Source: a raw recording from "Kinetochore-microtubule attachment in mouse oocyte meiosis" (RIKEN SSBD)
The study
The authors ask how the stability of kinetochore-microtubule attachments is regulated during meiosis I in mouse oocytes, including the roles of Aurora B/C kinase and the phosphatase PP2A-B56.

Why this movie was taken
The set appears to compare oocytes expressing mNeonGreen-Nsl1 (Nsl1 is a kinetochore protein), PP2A-B56ε-mNeonGreen, or PP2A-B56ε-mNeonGreen-Nsl1, in which the phosphatase subunit is joined to Nsl1. Which one this oocyte had is not recorded. Left panel: confocal fluorescence, maximum projection of 17 planes 1.5 µm apart, so depth is lost; green is the fusion, magenta is H2B-mCherry (chromosomes). Right panel: transmitted light, middle plane only. 0.068 µm per pixel, field about 30 µm, so only part of the oocyte may be in view. 150 frames about 5 min apart, 0 to 744.5 min; the meiotic stage at the first frame is not recorded. One frame is missing and black. Whole-field jumps are probably the microscope re-centring. Smoothed, gamma 0.8, fixed contrast per channel; a weak green channel may show mostly background. Bleaching is uncorrected.
Question the movie was meant to answer (inferred): where does the green fusion localise over time, and how do the chromosomes behave in an oocyte expressing it?

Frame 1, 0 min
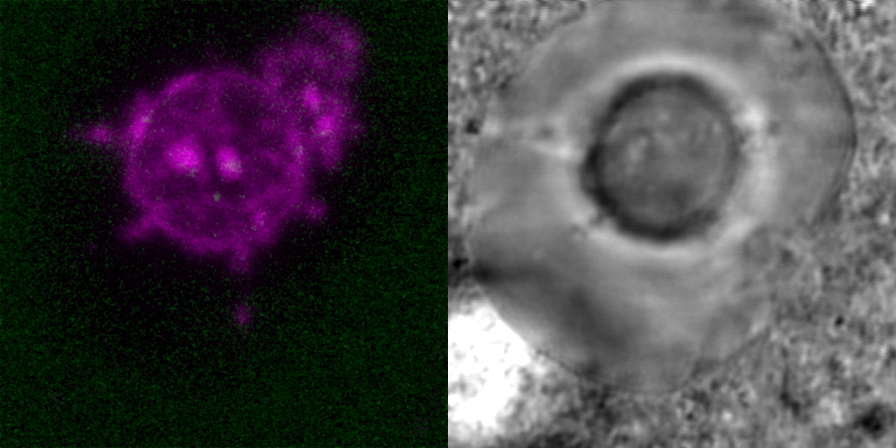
This is a fully grown mouse oocyte still arrested in prophase I, with its nucleus, the germinal vesicle, intact. A smooth nucleoplasm about 26 µm across is bounded against granular cytoplasm, and inside it sits a dense, round nucleolus. H2B-mCherry shows the chromatin wrapped around that nucleolus, with bright clumps and strands reaching into the nucleoplasm. This "surrounded nucleolus" arrangement is known from other work to mark transcriptionally silent oocytes that are competent to mature. The brightest clumps are probably clustered pericentromeric heterochromatin; the two that seem to lie within the nucleolus are more likely on its surface, flattened by projection.

When Cdk1 activates, the envelope normally breaks down, the bivalents condense, and a spindle forms without centrosomes. Kinetochores make many faulty attachments at first. Aurora B/C phosphorylation destabilises these, while PP2A-B56 opposes it and lets attachments stabilise before homologues separate at anaphase I. The experiment asks where the fusion goes, and whether chromosomes still align and segregate with it present.

For now the fusion is barely detectable. A few faint specks lie near chromatin and could be centromeres or noise, and a weak haze outside the nucleus may be cytoplasmic protein or autofluorescence. No spindle attachments can exist yet.

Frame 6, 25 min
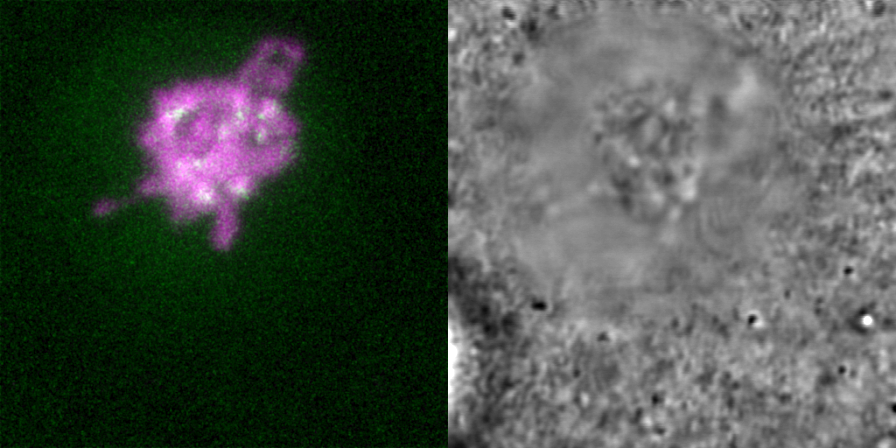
The oocyte has resumed meiosis: its germinal vesicle broke down between 20 and 25 min. The sharp nuclear boundary has gone, although the old nuclear area still excludes most granular organelles. The nucleolus was becoming mottled at 20 min and has now dissolved, leaving granular material among the chromosomes. Cdk1 activation probably drives both, since it is known to phosphorylate lamins, nucleoporins and nucleolar proteins. With the nucleolus lost, the chromatin shell has collapsed into a more compact, knobbly mass about 10 µm across, still too tangled to resolve individual bivalents.

The fusion was already collecting as puncta beside H2B-mCherry clumps from 5 to 20 min, so some of the specks noted at 0 min were probably genuine centromeres. At breakdown it rose abruptly over the whole chromatin mass, with brighter foci and a surrounding halo. Cytoplasmic fusion probably entered and bound chromatin and assembling kinetochores. Nsl1, as part of the Mis12 complex, could do this, but so could kinetochore-targeted PP2A-B56, so the construct remains undetermined.

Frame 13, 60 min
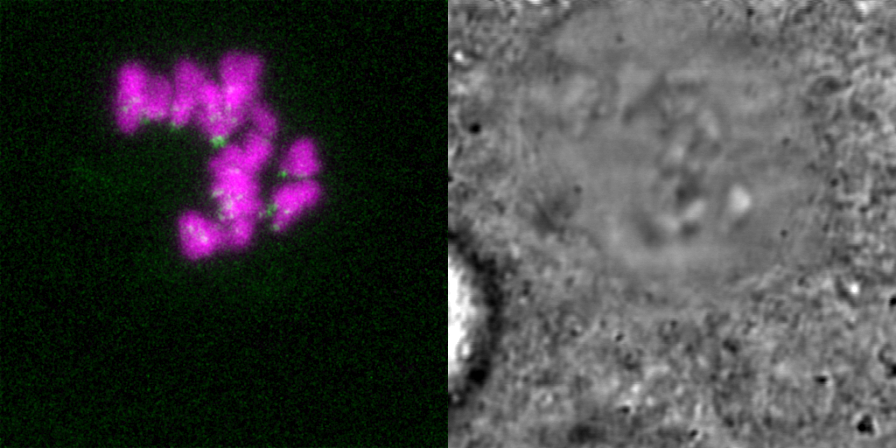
The oocyte has entered prometaphase, and its bivalents are individualising and spreading, probably over an assembling spindle. The chromatin first drew in its protrusions and stayed compact until 35 min. Lobes then emerged, and by 60 min discrete bivalents form an open arc about 14 µm across. Condensin-driven compaction probably explains their brighter, sharper H2B-mCherry.

Granular cytoplasm closed in on the old nuclear area by 30 to 35 min. A new clear zone then grew around the chromosomes from about 12 to 20 µm. Microtubules are unlabelled, but an expanding spindle ball that excludes organelles would explain this.

The fusion's halo and chromatin-wide signal faded by 35 min, so that association was transient, leaving small puncta that are probably kinetochores. Many lie on the arc's inner side, with arms pointing outward. In other mouse oocytes, bivalents form a similar "prometaphase belt" as early, mostly unstable attachments begin. There is no metaphase plate yet, and attachment stability cannot be judged.

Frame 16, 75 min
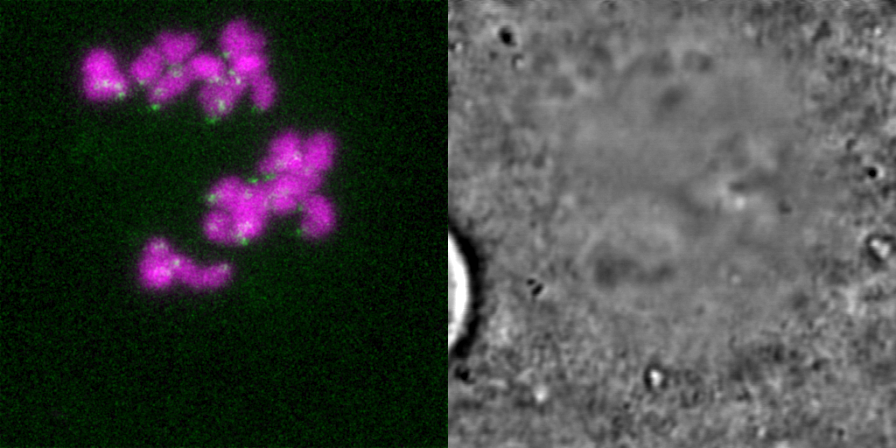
The oocyte's bivalents are still moving apart in prometaphase, and the arc has broken into groups without forming a plate. One cluster had split off by 65 min, the chromatin formed three clusters by 70 min, and it spread from about 14 to 19 µm by 75 min. The clear zone still surrounds it, so an enlarging spindle ball probably carries bivalents outward on its surface. Slow, steady spreading fits this better than rapid pulling of individual kinetochores. Because depth is lost, a rotating ring or belt could also appear to open, and the gaps may be partly bridged in depth.

The fusion's puncta are easier to assign now that the bivalents have separated. Many sit at or just beyond bivalent tips, as expected for kinetochores because mouse centromeres lie near chromosome ends. Several still face the central gap, but others lie within clusters or face elsewhere, so the inward bias is incomplete. The bivalents show no common alignment axis, giving no sign of widespread bi-orientation, although individual attachments cannot be judged.

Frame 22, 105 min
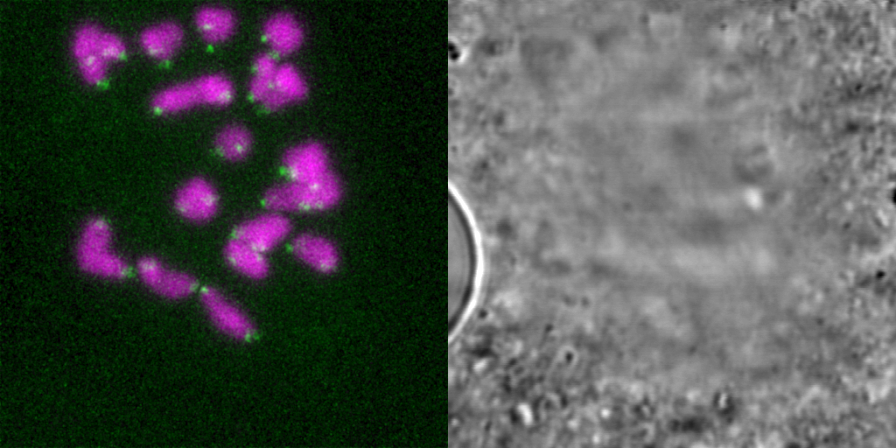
The oocyte remains in prometaphase, and its bivalents are dispersing individually. From 80 min they peeled off the clusters one by one, two rounded ones now occupying the former gap, while the whole set spread slowly from about 19 to 23 µm. The clear zone still surrounds them, so further growth of the spindle ball probably carries them apart, with motors or microtubule contacts resolving the clumps; a changing view of a three-dimensional ring could add to the apparent spread.

The fusion still marks puncta that fit kinetochores. On outlying bivalents at one edge, the visible puncta face the interior, whereas several elongated bivalents, including three strung end to end on the opposite side, carry puncta at both tips. Such elongation could be stretching by opposing microtubule forces, an early step toward bi-orientation, or simply a side-on view. Their axes differ and there is no plate, so any such forces are not yet coordinated along one spindle axis.

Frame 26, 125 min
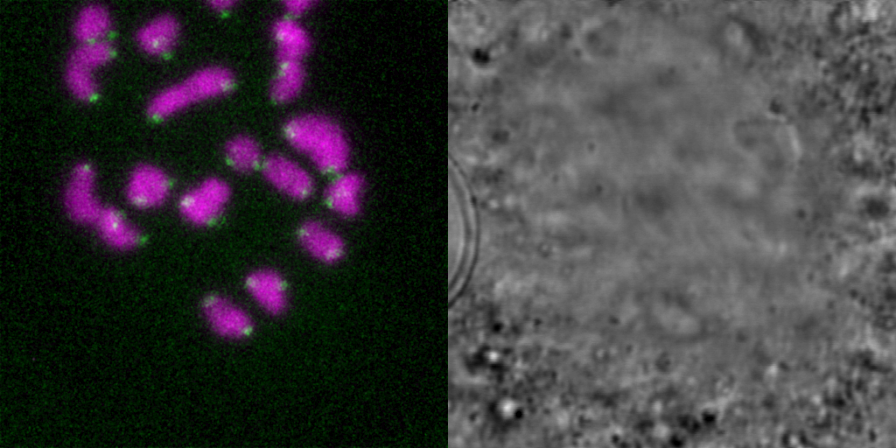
The oocyte is still in prometaphase, and its bivalents have now almost completely untangled without congressing. The V-shaped pair separated by 110 to 115 min and one member moved outward, while the trio at one edge of the array came apart by 120 min. About 19 bodies can be counted, close to the 20 bivalents expected in mouse. The end-to-end string described at 105 min lost its outer member by 110 min, so that contact was transient. Spreading has nearly stalled, reaching about 24 µm by 120 min; the edge bivalents cut off at 125 min reflect a field shift.

The fusion's puncta now commonly form pairs at opposite ends of bivalents, probably homologous kinetochores. The longest bivalent kept this stretched form throughout, favouring opposing pulls, although a long chromosome joined near its ends could look similar. Several neighbours share a rough axis, but the longest lies across it and some rounded bivalents show both puncta on one side. Any bi-orientation is therefore still local or incomplete.

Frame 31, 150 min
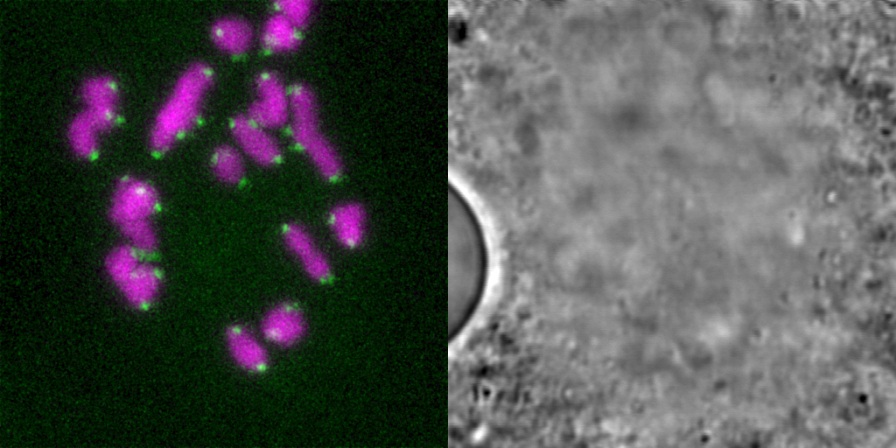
The oocyte remains in prometaphase, with its bivalents reorienting and shifting across the spindle rather than congressing to a plate. The two rounded bivalents near the centre moved to one side and joined their neighbours there by 135 min, leaving a hollow array. This looks like transport along microtubules over a roughly constant-sized spindle, though projection could make bivalents at different depths appear to touch.

The longest bivalent, which lay across its neighbours, swung about 35° closer to the array's long axis with fusion puncta still at both tips. Another near the far end lengthened from about 2.5 to 4 µm between its puncta. Both changes fit increasing opposing pull on homologous kinetochores, although tilting into the image plane could contribute. The apparently long body opposite carries additional puncta midway and is probably two bivalents end to end.

Bivalent axes still fan out, so bi-orientation may be spreading, but alignment has not followed.

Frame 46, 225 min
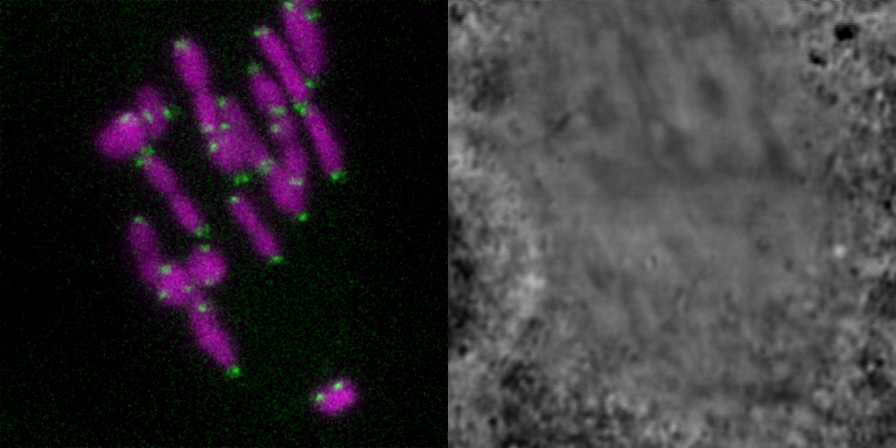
The oocyte's bivalents have turned onto a common axis, so the spindle has probably become bipolar and bi-orientation is spreading, still without a plate. The longest bivalent swung about 50° between 150 and 190 min, coming nearly parallel to its neighbours with fusion puncta still at both tips. By 225 min most elongated bivalents lie along this axis and the array has narrowed from about 20 to 16 µm, filling the former hollow. Faint streaks along the same axis in the clear zone are probably spindle fibre bundles. Known from other work, mouse oocyte spindle balls elongate into bipolar spindles over hours, which would align opposing pulls this way.

One member of the pair at the array's far end moved inward by 175 min. The other stayed behind and, between 200 and 225 min, turned so that both puncta face the array, probably mono-oriented near a pole.

The fusion remains on kinetochores; its dimmer haze at 225 min may partly reflect imaging.

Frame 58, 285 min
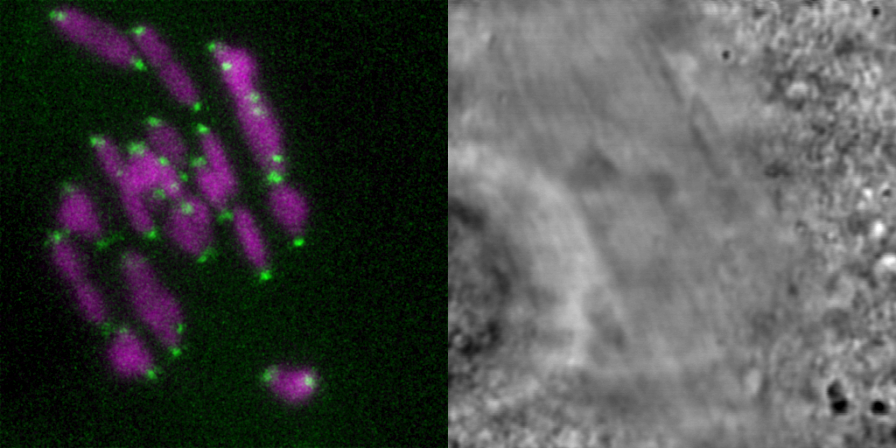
The oocyte stays in prometaphase: most elongated bivalents keep their shared orientation, with fusion puncta at both tips, but they still spread over about 25 µm along it and form no plate. Sharper parallel streaks in the clear zone support bundled spindle microtubules. Persistent stretching to 5–6 µm fits opposing pulls on homologous kinetochores, so bi-orientation seems to be outpacing congression. Neighbours shuffle, overlap and separate with little net gathering; one bivalent at the array's far edge now splays outward, perhaps following curved spindle fibres.

The isolated bivalent has not rejoined the others. Its puncta separated from about 1.6 to 2.8 µm and now lie on opposite sides, roughly across the common axis. Its kinetochores are probably under tension, but not yet properly bi-oriented, unless tilt explains the change.

The rounded body edging into one side of the clear zone is probably the smooth droplet that has lain beside the nucleus and spindle since the start, now out of focus. It is probably oil left by microinjection and could press on the spindle, although the bivalents and fibres pass it without an obvious bend. The fusion's haze was back by 230 min and varies from frame to frame, so its dip was probably imaging.

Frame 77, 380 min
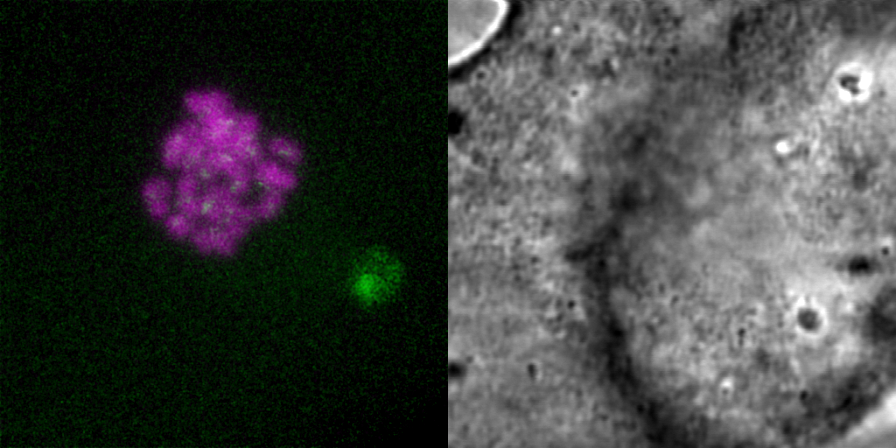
The oocyte has gone through anaphase I and is completing cytokinesis. The isolated bivalent had turned onto the common axis and stretched by 295 min, suggesting it bi-oriented, and it joined the array by 305 min. At 315 min most bivalents formed a broad band, but two remained outside it, one of them still well outside at 325 min, so this was never a tight plate. Homologues separated between 325 and 330 min, probably through APC/C-driven separase activity: long bivalents became many short bodies, with fusion puncta leading toward opposite poles. One body runs ahead of its group. By 335 min the visible sets lie about 22 µm apart, both cut by the field edge, so equal segregation cannot be checked. From 350 min one set remains in view, compacting to about 10 µm by 380 min.

The fusion dimmed at kinetochores from 340 min and appeared in bright streaks without H2B-mCherry midway between the sets, where the furrow closes in; they condensed to one body by 355 min, which dims in view at 380 min. This fits central spindle becoming midbody. In other cells PP2A-B56 acts with KIF4A at the anaphase central spindle (PMC7108865), whereas Nsl1 is not expected there, which favours a B56ε-containing construct without proving it.

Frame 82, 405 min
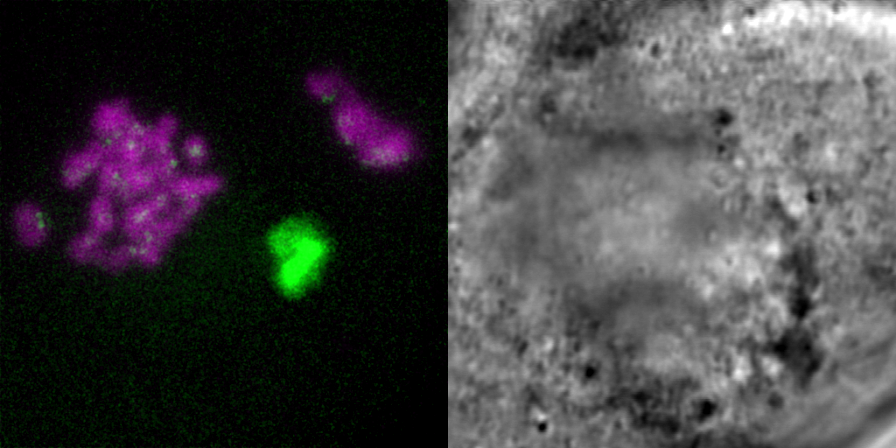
The oocyte has probably moved into meiosis II prometaphase. Its retained chromosomes did not decondense into a nucleus but loosened within a clear zone, and one peeled away from about 385 min to lie a few micrometres apart. As in early meiosis I, a newly assembling spindle could be spreading them, with Cdk1 activity rising again. Fusion puncta are clearer at 405 min, including a close pair on the separated chromosome, probably sister kinetochores. This suggests renewed kinetochore binding, although better focus could contribute.

A second, elongated chromatin mass with puncta appeared abruptly at 405 min, together with the bright fusion body, which had been lost from view by 395 min. Their joint return fits an imaging-depth shift rather than loss and remaking of the protein body. The mass is therefore probably the other homologue set, in the first polar body, and the fusion body the persistent midbody. The second set is too overlapped to count, so equal segregation remains unproven.

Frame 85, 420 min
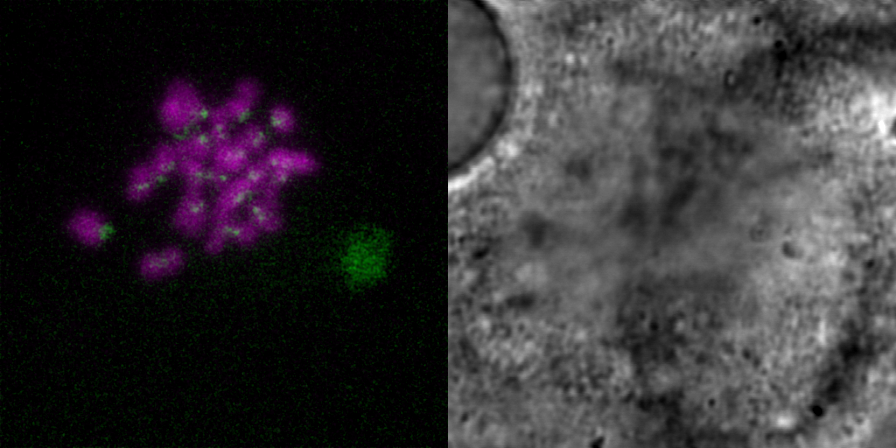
The oocyte appears to continue into meiosis II prometaphase, its retained chromosomes spreading and untangling as in early meiosis I, probably over a re-forming spindle in the smooth, organelle-poor zone. The set opens from about 11 to 13 µm, and gaps appear between individual bodies. A chromosome at its edge extends outward by 415 min and detaches by 420 min, while the earlier outlier neither rejoins nor moves further away. There is no plate or shared orientation, so congression has not begun.

The fusion persists as puncta, many in close pairs that fit sister kinetochores. Their visibility across four frames supports renewed or retained kinetochore binding over a chance of focus. The outlier's puncta face the group, perhaps because it is mono-oriented, although attachments cannot be seen.

The probable polar-body set vanishes at 410 min, and the midbody then blurs and dims, again suggesting drift out of the imaged depth rather than disassembly. The smooth sphere beside the chromosomes, free of chromatin, is probably the same injection droplet that lay next to the nucleus and the first spindle. No border is visible between them, which modestly supports this set being the one kept by the oocyte.

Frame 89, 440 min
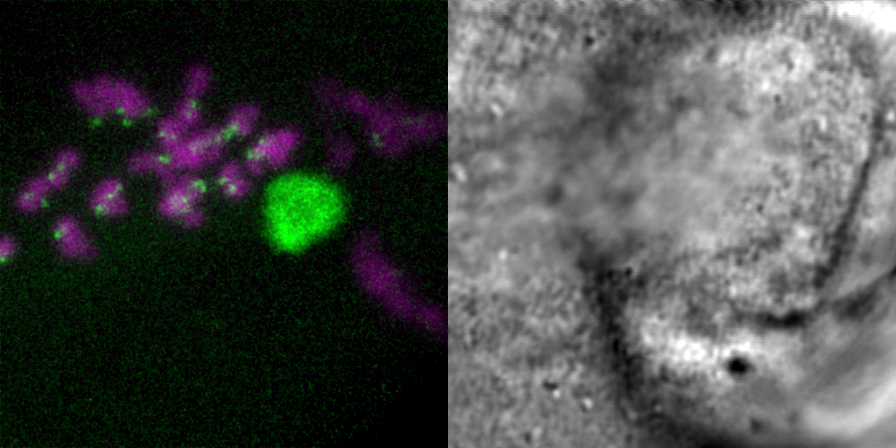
The oocyte continues its meiosis II prometaphase, and the retained chromosomes now separate rapidly into individual bodies, without a plate. The array lengthens from about 17 to at least 20 µm by 430 min while its width barely changes, and chromosomes from its edge leave the central group. Directional spreading fits microtubule transport along an elongating spindle, although a turning array could look similar. Several chromosomes share a rough axis at 440 min, but others do not, so any bipolar order is incomplete.

Fusion puncta, many in close pairs, persist on the chromosomes and fit sister kinetochores. A rounded cluster at the edge carries a row of them facing the group at 425–430 min, perhaps several centromeres directed toward one pole.

The fusion body returns sharply by 425 min, supporting drift rather than disassembly. At about 5 µm wide it is large for a midbody, perhaps seen end-on; an aggregate is possible. Chromatin reappears on either side of it, one mass with puncta. These are probably parts of the polar-body set, incompletely imaged, so segregation still cannot be checked.

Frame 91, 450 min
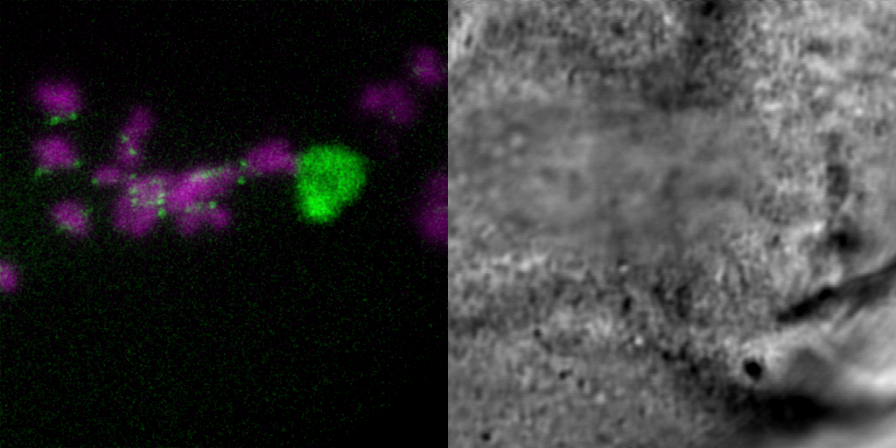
The oocyte is still in meiosis II prometaphase, but part of its chromosome set is now drawing together and orienting along the spindle. Several chromosomes joined a central group by 445 min, which at 450 min is about 8 µm long. Others stay behind at the array's edge, and one lies against the fusion body or overlaps it in projection, so there is no plate.

The fusion's puncta now form side-by-side pairs, especially on the edge chromosomes, where they lie roughly along the clear zone's long axis while the chromatin points away. Because mouse centromeres lie near chromosome ends, this is how sister kinetochores pulled toward opposite poles would look. Bi-orientation is therefore probably spreading inside an elongating spindle, which would explain the band-like clear zone. Tilt could still mimic it.

The fusion body persists. The chromatin beyond it now appears as separate bodies, but no clear membrane isolates them in the middle plane, so their place in a polar body remains provisional.

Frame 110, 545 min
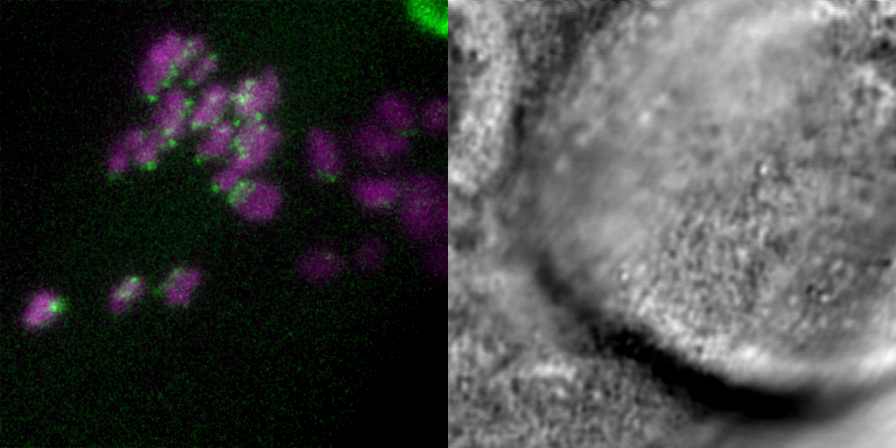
The oocyte stays in meiosis II prometaphase, but most chromosomes have now moved together into one broad, loose group. The 450 min gathering was transient: the group reopened by 480 min over about 25 µm, and then most chromosomes drew together between 500 and 530 min, into a group about 14 by 12 µm at 545 min, too wide to call a plate. Close fusion pairs, probably sister kinetochores, lie on many chromosomes, often on a similar axis, as spreading bi-orientation would produce. Three chromosomes are left 7–8 µm or more to one side; the outermost has its puncta facing the others and may be mono-oriented.

At 480 min about 19–20 bodies can be counted, compatible with the expected 20 dyads, although overlap and field edges prevent proof of equal segregation.

A curved cell boundary swept across the chromosomes in the middle plane without visibly displacing them. It is probably the polar-body border at another depth, so which cell holds the outliers is uncertain. The fusion body looks ring-like at 515–530 min, fitting a midbody ring seen end-on, or a hollow aggregate.

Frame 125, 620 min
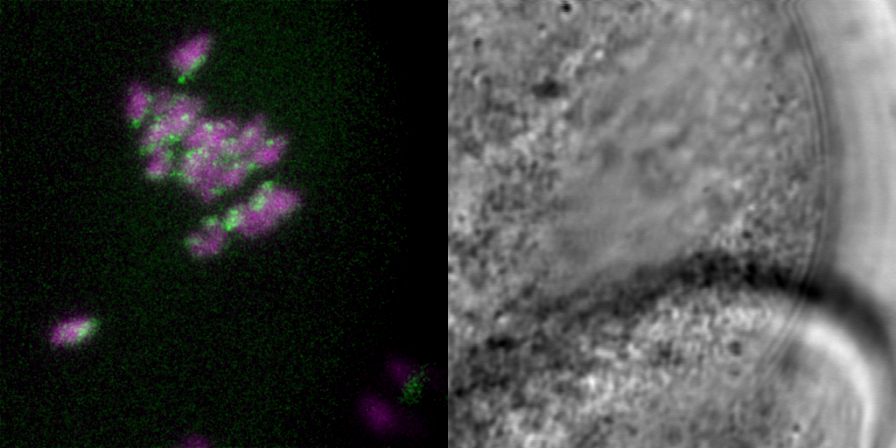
The oocyte is still in meiosis II prometaphase, its chromosomes being gathered into a band across a probably bipolar spindle. Two of the three outliers had apparently joined the main group by 560 min, suggesting that they share its spindle. Over the next hour the open group closed up, and a straggler near one end reached its neighbours by 610 min. The core of the band is about 11 by 7 µm and lies roughly across the smooth clear zone's axis, with many close fusion pairs, probably sister kinetochores, oriented along that axis, as bi-orientation predicts. It is still not a tight plate, because an end chromosome has edged away by 620 min, and with both ends included the group is about 14 by 10 µm.

The last outlier has stayed about 11 µm away. Its puncta mostly face the band, so it may be mono-oriented near a pole.

The second set drifted away and by 620 min lies beyond the curved cell boundary, which strengthens its assignment to the polar body. The outlier lies near that boundary in projection, so its cell is not certain.

